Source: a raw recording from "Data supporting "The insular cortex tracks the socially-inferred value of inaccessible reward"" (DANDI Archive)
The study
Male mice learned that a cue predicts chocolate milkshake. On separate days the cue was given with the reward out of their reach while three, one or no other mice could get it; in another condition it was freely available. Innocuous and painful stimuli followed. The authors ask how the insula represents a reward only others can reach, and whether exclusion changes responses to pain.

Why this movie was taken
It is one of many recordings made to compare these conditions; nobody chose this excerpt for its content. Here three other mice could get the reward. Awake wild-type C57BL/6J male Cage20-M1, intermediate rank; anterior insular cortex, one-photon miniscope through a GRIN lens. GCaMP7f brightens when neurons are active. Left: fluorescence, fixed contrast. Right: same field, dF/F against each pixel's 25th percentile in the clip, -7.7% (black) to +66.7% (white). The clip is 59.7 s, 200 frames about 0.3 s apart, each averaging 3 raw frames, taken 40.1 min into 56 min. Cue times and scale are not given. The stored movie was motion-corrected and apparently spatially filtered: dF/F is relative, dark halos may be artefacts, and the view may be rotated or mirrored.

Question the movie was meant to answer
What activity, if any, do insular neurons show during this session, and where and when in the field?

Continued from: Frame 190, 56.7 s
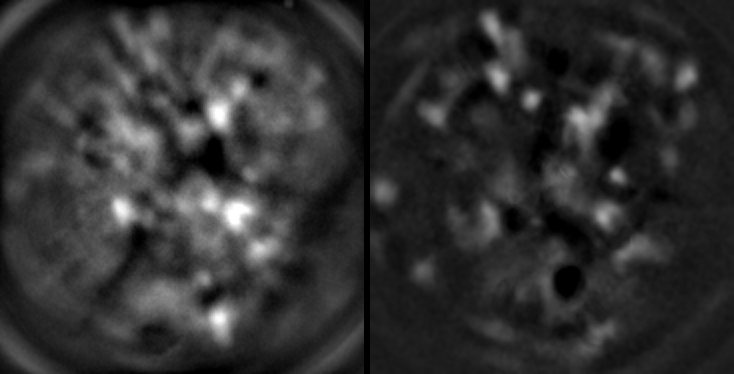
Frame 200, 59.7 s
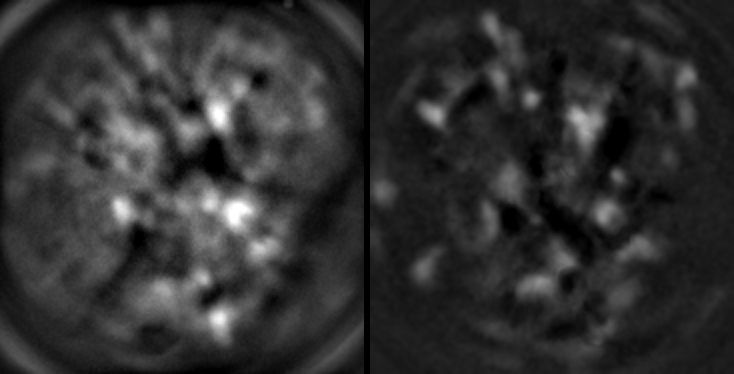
The insula ends the clip still handing activity from one small set of neurons to another. Beside a round dark patch toward the lens rim, a source emerges around 57.6 s and strengthens through 59.1 s, and a second rises on the patch's inner side. Both brighten modestly in raw fluorescence, so neighbouring cells are probably spiking repeatedly, perhaps with shared local input. The dark patch marks the neuron active near 38 s, which has since sunk below its own baseline. It shrinks and partly fills from about 58.2 s as its neighbours rise, the opposite of what a halo from them would do; light spreading from them could account for it.

The forked signal loses its slanting arm while its head rounds up and stays bright, so at least two separately active parts were involved. An outer source near the strands brightens by 58.8 s as its neighbours fade, and a diffuse central patch grows slowly.

Across the minute, activity is mostly sequential, with partial overlaps and several cells firing more than once. No field-wide burst is visible, though the movie's filtering would largely hide one. Without cue times, none of it can be tied to exclusion from reward.

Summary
Insular neurons spike, calcium enters, and GCaMP7f brightens; clearance then dims it. Over this minute, small, changing sets of cells did this in overlapping sequence. One central neuron was high from 0 s and faded from around 15–19 s, as the cell above it rose to near the top of the scale by 18 s and then declined slowly. Several sources climbed around 5–7 s. From about 20 to 31 s, recruitment spread outward, including rim and opposite-flank sources. The compact opposite-flank neuron emerged at 29.4 s inside a dark patch, peaked at 39.3 s, rebrightened near 47 s and then faded. Broader patches appeared around 39–41 s, when focus or blood-absorption shifts were plausible. Local groups followed at 45–49 s and 54–57 s, and activity was still changing hands at 59.7 s. About half of 68 detected sources rose more than once, so cells were re-recruited as well as replaced. The sharper rises took about one to three seconds, but fades were slow everywhere: signals took a median of about 7 s to fall by half. A long fade therefore does not show continued spiking; plateaus and renewed rises are better evidence.

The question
The movie answers this partly. It clearly shows localised activity: scattered cell-sized sources across the central and middle field, plus a lens-edge cluster, with weaker or less certain signals at the margins. The frames at 0.0, 19.2, 30.9, 43.8 and 59.7 s show different cells active, and the same sources brighten in raw fluorescence. Small groups rose together near 6, 25 and 55 s, but onsets clustered no more than when each cell's onsets were shifted randomly in time. That test would detect about twelve extra cells firing together, but might miss fewer. A field-wide burst cannot be excluded, because filtering probably keeps the frame mean constant to about 0.1%. Exact cell counts, cell types and anatomical directions remain uncertain because of blur, filtering and possible rotation. Without cue times or behaviour, none of the activity can be tied to reward, exclusion or pain. The same mouse's tone-only recording shows similarly staggered activity and equally slow fades, so this pattern alone does not mark exclusion. In other work, some agranular insular neurons are selectively active during social interaction (PMC7529241), which aligned behaviour could test here.

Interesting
1. Thirty of 68 sources stayed above half their peak for ten seconds or more. The central neuron's long plateau and the compact one's repeated rises suggest real persistent or recurrent firing, which could support a lasting internal state. Much of the rest may be slow clearance: fades had similar time constants, about 5 s at their fastest, in two other recordings, one from another mouse. In slice boutons jGCaMP7f falls by half in about a tenth of a second (PMC12045362), so calcium handling, expression level or continued firing must slow it here; the movie cannot say which. Simultaneous electrical recording would calibrate it.

2. Neighbours often diverged, as when activity passed from the central neuron to the cell above it (15–19 s). This could reflect local competition through inhibitory cells, or simply independent inputs. Sources about one cell-width apart were more opposed than time-shifted traces here (correlation −0.21, chance −0.12 to 0.14), but not in the two other recordings, and filtering or overlapping sources may contribute. Competition remains a guess; silencing interneurons would test it.

3. Several dark patches coincide with neurons active at another time: the cell above the centre (dark before 4 s and near 45 s), the compact neuron before 29 s, and a lens-edge neuron after 47 s. They are probably quiet cells below their own baseline. I am moderately confident for these three. Other patches remain ambiguous: sources carry a measured surround of about 5% of their own rise, and blood absorption can also change apparent fluorescence (PMC12119086). Unfiltered data with a calcium-independent reference channel would help.

